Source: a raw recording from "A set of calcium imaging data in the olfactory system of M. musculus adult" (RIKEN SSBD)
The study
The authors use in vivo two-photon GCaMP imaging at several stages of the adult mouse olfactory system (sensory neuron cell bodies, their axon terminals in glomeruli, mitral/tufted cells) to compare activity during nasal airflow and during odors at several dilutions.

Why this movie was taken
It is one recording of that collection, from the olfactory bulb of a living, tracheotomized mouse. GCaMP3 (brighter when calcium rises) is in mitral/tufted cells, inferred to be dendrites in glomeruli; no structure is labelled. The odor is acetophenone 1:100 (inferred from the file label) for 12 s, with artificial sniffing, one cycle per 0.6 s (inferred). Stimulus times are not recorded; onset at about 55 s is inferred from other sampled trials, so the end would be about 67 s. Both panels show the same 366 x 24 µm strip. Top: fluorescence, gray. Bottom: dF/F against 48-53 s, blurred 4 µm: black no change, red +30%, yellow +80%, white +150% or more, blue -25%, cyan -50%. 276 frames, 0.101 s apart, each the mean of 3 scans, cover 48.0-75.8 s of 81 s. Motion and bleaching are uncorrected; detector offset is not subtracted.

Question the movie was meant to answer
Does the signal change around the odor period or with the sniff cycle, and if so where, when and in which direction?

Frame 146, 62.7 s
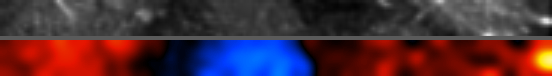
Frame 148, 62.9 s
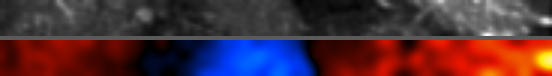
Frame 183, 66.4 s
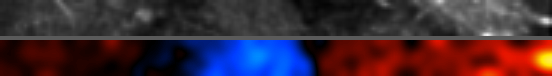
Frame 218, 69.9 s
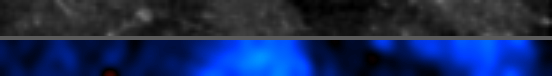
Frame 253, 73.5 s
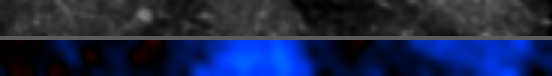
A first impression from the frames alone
Gap-side dendrites gain calcium as the neighbouring glomeruli lose theirs near odor end. Seen: this zone is weakly raised during odor (about 13% in the notes). It climbs to about 24% near 67.5 s, stays positive at 67.8 and 68.6 s, and has faded by 69.4 s. The brighter tuft beside it has already fallen well below baseline, and a sharp oblique border separates the two signs. The notes say the bump recurs in three other trials of this field. Inference: a separate unit is released from inhibition, or gives a true offset response, as the neighbouring drive stops. The short duration and opposite sign make passive indicator decay unlikely. Residual axial motion and a dim baseline that inflates percentages remain possible.

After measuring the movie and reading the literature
A dim neighbour brightens when the smell stops
In the smell centre of a living mouse, one dim patch of nerve-cell branches that was already active during an odor rose a little further for about a second around the inferred end of the odor, while the bright patch beside it went quiet, in all four recordings of the same field that we opened.

What caused this rise could not be tested: odor-valve times are missing, and the trials share one odor, dilution, duration and field. The one indirect test of inhibition, whether stronger sniffs in the tuft go with weaker ones in the patch, did not support it (r +0.45, +0.35, +0.28, -0.23).

What is seen is solid but small. A dim patch beside a bright mitral/tufted tuft is mildly active during odor. Around 67-68.4 s, as the tuft falls below its baseline, the patch rises from 6.4 to 10.7 gray units above baseline, then drops below it. This happens in 4 of 4 trials, with the same map (r 0.95-0.97), beyond all sliding-window fluctuations and for all seven ROI choices. It is an absolute change, without clipping, saturation or sideways drift that could make it. A small focus change is not excluded.

The patch is a functional unit separate from the tuft. In 4 of 4 trials its sniff-locked signal lags the tuft by 243-255 degrees, while gap pixels that darken follow the tuft within 8 degrees. It also starts 0.3-0.4 s later at odor onset. One gap dendrite belongs to the tuft, so 'gap dendrites' is too broad.

The rise is mainly a raised level. Sniff locking continues within 18 degrees of the odor-period phase in 4 of 4 trials, but the oscillation does not grow. The bump is smaller than the patch's own early-odor peak, and in one of four trials its highest frame only ties the plateau's highest (33.4 against 33.3). I withdraw my earlier description of three larger extra peaks: only the second is a local maximum in all four trials.

My best guess, at about 45%, is residual odor sampled by ongoing sniffs while inhibition or high-dose suppression wanes; rise-then-fall concentration curves are common in such glomeruli. A true offset or rebound response is about 30%. Airflow alone also paces the tuft, so sniff locking does not decide between them. Published work with little evidence for lateral suppression counts against the first.

The nearest paper I opened reports anticorrelated post-odor activity and rebound in mitral/tufted glomeruli; offset cells and decrement-sensitive cells are also in print. What is left as new is one already-excited, late-phase patch rising further for about a second, in one field. The source paper was not readable, so it may already plot this. A new case of a known kind.

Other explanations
1. True offset or rebound response without residual odor: about 30%. For: timing, opposite sign to tuft, raised mean level rather than larger sniff peaks, published OFF responses. Against: the patch was excited and not suppressed during odor, and keeps a sniff oscillation above its baseline.
2. Peripheral cause (slow input, or sensory neurons released from odor block or antagonism): about 13%. Not testable here. Slow input alone explains persistence but not a rise in level.
3. Axial motion or focus, locked to odor end: about 7%. Against: in-plane shift at most 0.3 display px, about 0.2 um; flank image pattern is kept, bump-late r 0.96-0.98; opposite signs follow sniff phase. For: sharpness of a stable left region rises from 0.038-0.043 late to 0.043-0.048 in the bump in all 4 trials, probably because its diffuse odor signal fades, but a small focus change is not excluded.
4. Decay or latency only: under 5%. A fixed delay of about 0.42 s (250 deg) carries the plateau to about 67.0 s, not a higher level at 67.6 s.
5. Tuft bleed-through: wrong sign and wrong phase; under 1%.
6. Signal from interneurons or glia rather than M/T cells: not excluded, since the cell type is inferred. It changes the owner of the signal and may coexist with any cause above.

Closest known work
Nearest: PMC13066794 (passages opened). Two-photon imaging of M/T glomerular dendrites in awake mice; ON and OFF patterns anticorrelated, with rebound of suppressed glomeruli, suggested to reflect release of odor-evoked inhibition. Same: neighbouring M/T glomerular signals of opposite sign after odor. Differs: here the unit was already excited during odor, its rise lasts about 1 s and keeps a late sniff phase under fixed artificial sniffing. That detail, in one patch, is all that is left as new.
PMC3578271 (passages opened): juxtaglomerular OFF cells whose response follows odor duration. Differs: interneuron-layer cell bodies, duration varied.
PMC6397952 (passages opened): M/T cells that respond to concentration decrements within a sniff. Differs: no neighbour comparison.
PMC11908152 (passages opened): M/T glomeruli with increasing-then-decreasing concentration curves, explained by interglomerular inhibition. Mechanism only.
PMC12236928 (passages opened): M/T cells of late-activated glomeruli suppressed by early ones. No odor-end result in passages read.
PMC8059884 (passages opened): prolonged glutamate input outlasting odor, and little evidence for M/T suppression by lateral inhibition; counts against the inhibition reading.
PMC3610170 (passages opened): odor offset can look like a response if sniffing changes. Here the measured sniff rhythm stays regular during odor and the flank's phase is kept through the bump.
PMC6597857 (passages opened): diverse inhalation-linked latencies among M/T cells under artificial inhalation; makes a late-phase unit ordinary.

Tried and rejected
Could processing produce it? Each frame averages 3 scans (0.1 s) and the sniff is 0.6 s, so averaging cannot make a 1 s bump; 4 um blur and display smoothing mix neighbours, and the falling tuft would pull the flank down. No flank pixel is clipped at black and no bump frames saturate in any trial. The 28 s excerpt holds the whole event and its baseline. The strip cuts the patch at its lower edge, so its full extent is unseen. The unsubtracted offset changes percentages, not the sign.
Rejected: dim-baseline inflation, in-plane drift, repeated or copied frames, plateau fluctuation, one lucky ROI, tuft bleed-through, latency alone.
Withdrawn from my first version: 'three extra, larger sniff-locked peaks'. With 0.2 s means, the first predicted peak is lower than the following trough in 4 of 4 trials; the second is a local maximum in 4 of 4; the third in 3 of 4. Oscillation amplitude does not increase.
Found against the inhibition reading: no sniff-by-sniff antagonism.
Found against the title's plural 'glomeruli': only the tuft falls steeply as the patch rises; the left field falls more modestly (+20% to -6% in main) and the middle glomerulus was already 28-42% below baseline.

